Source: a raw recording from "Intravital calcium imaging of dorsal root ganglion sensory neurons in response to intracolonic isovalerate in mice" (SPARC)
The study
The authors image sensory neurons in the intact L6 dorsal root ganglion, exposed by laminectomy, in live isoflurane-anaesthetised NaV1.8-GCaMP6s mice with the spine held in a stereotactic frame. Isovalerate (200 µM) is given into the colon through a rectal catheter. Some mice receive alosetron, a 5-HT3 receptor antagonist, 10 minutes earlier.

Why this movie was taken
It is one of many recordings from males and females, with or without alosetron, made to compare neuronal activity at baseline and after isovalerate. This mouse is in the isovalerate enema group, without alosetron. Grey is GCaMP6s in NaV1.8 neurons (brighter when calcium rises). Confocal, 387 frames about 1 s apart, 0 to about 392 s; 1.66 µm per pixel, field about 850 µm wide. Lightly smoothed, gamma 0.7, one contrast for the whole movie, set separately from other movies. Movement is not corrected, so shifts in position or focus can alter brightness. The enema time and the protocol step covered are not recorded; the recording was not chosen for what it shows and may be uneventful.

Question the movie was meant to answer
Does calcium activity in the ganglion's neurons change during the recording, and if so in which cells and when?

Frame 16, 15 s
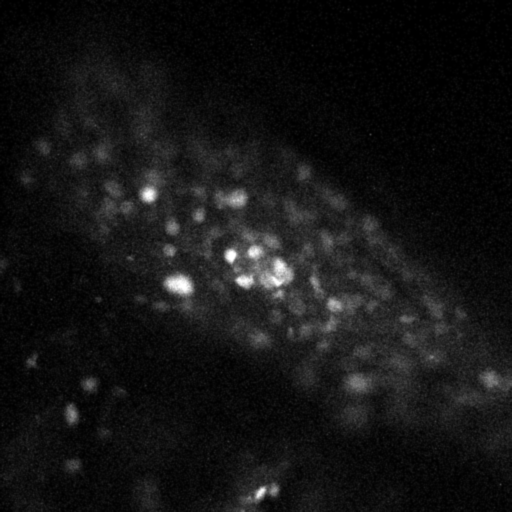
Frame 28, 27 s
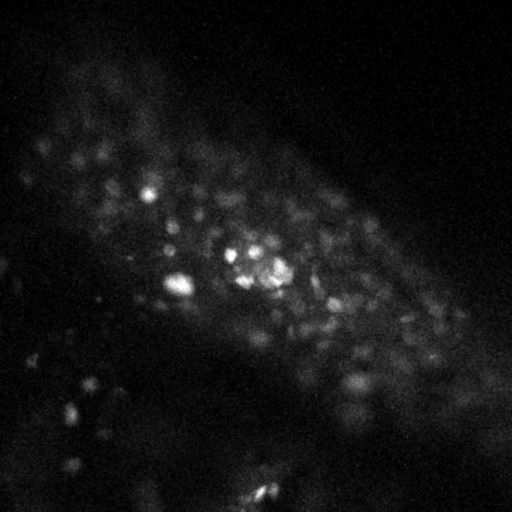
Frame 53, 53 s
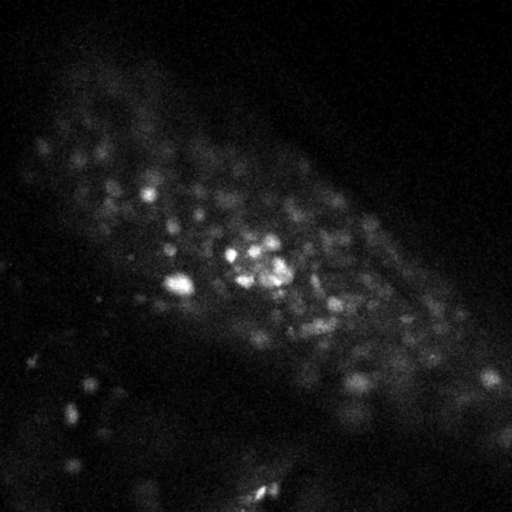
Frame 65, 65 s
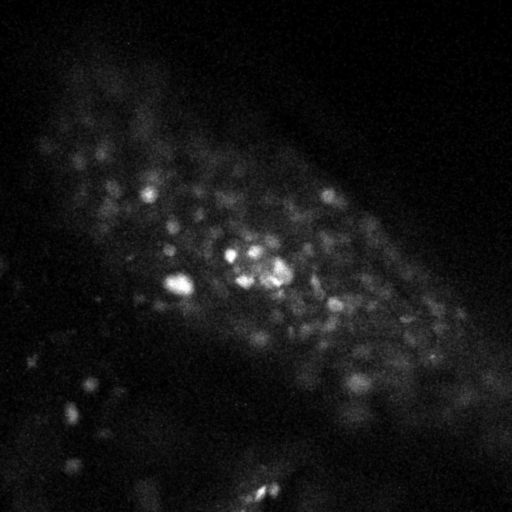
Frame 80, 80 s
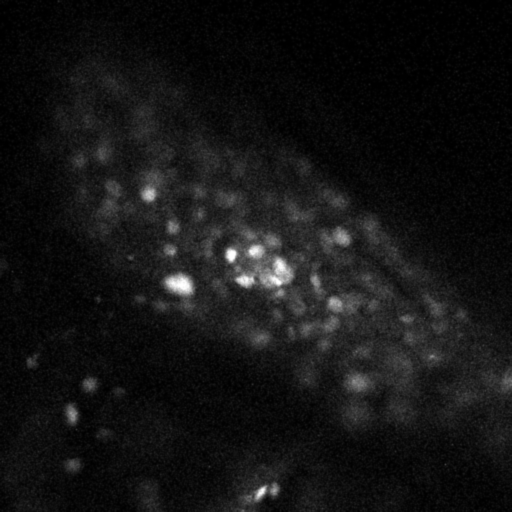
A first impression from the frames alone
Two spatially interleaved sets of DRG neurons fire together repeatedly, with variable membership and strength. Seen: group A lights near 15, 162, 268 (weak) and 387 s; group B near 53, 153 and 205 s and weakly near 255 and 297 s. Members are separated by silent neurons. Participation varies: at 268 s the soma below the isolated cell dominates while the pair and small neuron are weak; at 303 s the row fires without the bordering soma; at 387 s the row joins group A. Known: DRG neurons have no conventional chemical synapses between somata, and satellite glial coupling is mostly local. Inference: the sets could be afferents with shared receptive fields on one or two organs that contract intermittently. The ganglion would then read out visceral events whose strength sets recruitment. A similar pattern in an alosetron recording means the 5-HT3 route is not needed for such bursts.

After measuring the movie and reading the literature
Scattered sensory neurons repeatedly fire as a team
In a ganglion at the base of one anaesthetised mouse's spine, the same nine scattered sensory neurons lit up within one to four seconds of each other in four bursts over six and a half minutes (all nine in three bursts, seven in one), whereas a proposed second team is not firmly established.

The claim was of two sets of neurons firing together repeatedly. One set holds; the second does not hold as stated; the cause cannot be tested here.

Set A is nine somata. All nine fire at frames 18, 163 and 384 and seven of nine at 266. When each event is hidden in turn, clustering on the rest returns the same nine cells, and these are over-represented in the hidden event all four times (p 5e-5 to 7e-6). Correlation is 0.80 against a shuffle maximum of 0.13, and 0.68 against 0.10 on raw traces. Rises fall within 1.1 s in two events, 1.9 and 3.6 s in the others. Bright quiet neurons stay flat and the central reference does not move unusually, so neither movement in the plane nor display processing explains it. Axial movement is unmeasured.

Set B is gathered mostly by one event at 205, in which all nine fire; elsewhere 2 to 6 of nine do. Only one of five hidden-event tests is clearly positive. Five of nine A members join the 205 event, so the sets are not exclusive, and B does not lead A more than random shifts would.

Members of both sets are spatially intermixed, 14 of 18 having a nearer cell outside the sets than their nearest partner. This is unlike the nearest paper I opened, on clustered firing of adjacent injured neurons, never seen in sham mice (PMC12140901). Scattered colorectal somata are known in L6 (PMC6513768), so shared tissue input is the best inference. A twitch, pelvic floor, bladder or colon could supply it. A is, however, a little more compact than random sets. The reader's notion that strength sets recruitment fails as a single scale, since cells 3 and 7 swap rank between events.

In five other movies, four exceed shuffles for synchrony and F206 does not. A clearly recurring set appears in one, M15-1c, with 9, 8 and 9 of nine cells at 17, 377 and 395, though defined on the same data, and its first burst coincides with that movie's largest displacement. Two of three alosetron animals show bursts, but drug timing is unrecorded, so 5-HT3 independence is untested.

The record does not mention synchrony; the probable paper was not accessible. What remains new is one recurring, scattered nine-cell set in one mouse, with moderate support in one other, in a ganglion without deliberate nerve injury. Co-firing of afferents sharing a stimulus is expected, hence a new case of a known kind. Bladder and colorectal pressure with EMG during imaging would decide.

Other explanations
All percentages refer to set A; the first is a sub-case of shared peripheral drive.
1. Somatic afferents driven by a twitch or body movement: about 25%. For: L6 also carries non-visceral afferents (established knowledge); M15-1c's frame-17 burst coincides with that movie's largest displacement (1.27 px); 0.25 px shift at 203-208 in the main movie. Against: no unusual in-plane displacement at A events in the central reference.
2. Mechanical or vascular excitation within the ganglion, or exposure injury: about 13%. For: laminectomy; late position change before 384. Against: published clusters are of adjacent, injured neurons and never seen in sham mice (PMC12140901).
3. Central antidromic volleys (dorsal root reflex): about 9%, untested.
4. Gap-junction, glial or chemical coupling: about 5%. Against: nearer ROIs outside the sets for 14 of 18 members; untested by drug.
5. Motion, focus or scattered light: under 3% for A. In the 205 event a diffuse glow raises dim ROIs at 200-215 and could add weak false members to B, about 15%.
6. Chance overlap of independent rhythms: excluded for A; not excluded for B's nine-cell set.

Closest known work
Nearest opened: PMC12140901 (passages), clustered firing in lumbar DRG after nerve injury. Same: spontaneous simultaneous firing of groups of somata in vivo. Different: adjacent, almost all injured neurons, never in sham, tied to vessel movement. Left as new: the same nine scattered somata recurring in an L6 ganglion without deliberate nerve injury, shown in one mouse with moderate support in one other.
PMC6513768 (opened, passages): 791 mouse colorectal afferents, 90.8% in L6, most classes scattered, high-threshold muscular clustered caudally. Ex vivo, imposed stimuli; no recurring spontaneous sets in passages read.
PMC11017743 (opened, passages): spontaneous GCaMP6s activity in L4, silenced by lidocaine on the nerve; no sets in passages read.
PMC6625980 (opened, passages): about 4% of DRG neurons spontaneously active under anaesthesia; no sets in passages read.
PMC9200837 (opened, passages): bladder afferents, no in vivo ganglion imaging in passages read.
PMC13257258 (opened, passages): review of the isovalerate work.
PMC7991386, PMC5106201: abstract openings only.

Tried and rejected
Against the reading: (a) B held-out events p=0.075, 0.54, 0.22, 0.05, 0.004; (b) 205-set overlap p=0.04-0.15; (c) B leading A by 0-15 s: best r 0.12, reached by 12% of all shifts, so the 'B then A' idea in my first version is dropped; (d) co-active cell count only just above its shuffle maximum (17 v 16); (e) A more compact than most random sets; (f) recurrence in only 1 of 5 other movies, none above null in F206; (g) M15-1c overlaps at 79 and 377 p=0.08-0.09; (h) cell 2 failed the second-half test; (i) 0.25 px shift at the 205 event and a late position change before 384; (j) displacement at frame 292 in one lower reference patch reached 6 SD, against a 95% level of 5.4. Spatial segregation of A and B was tested and not found. Lower-left trio (53, 55, 72) excluded as it ends with the late position change. Axial movement cannot be measured. First six-movie script produced no output and was rerun.
Processing: the supplied frames are lightly smoothed with gamma 0.7 (undone here), single plane, no projection or averaging over time; set A survives without registration, background subtraction or temporal smoothing, and smoothing over a few pixels cannot link somata 35-714 µm apart. The complete 387-frame file was used, not an excerpt.

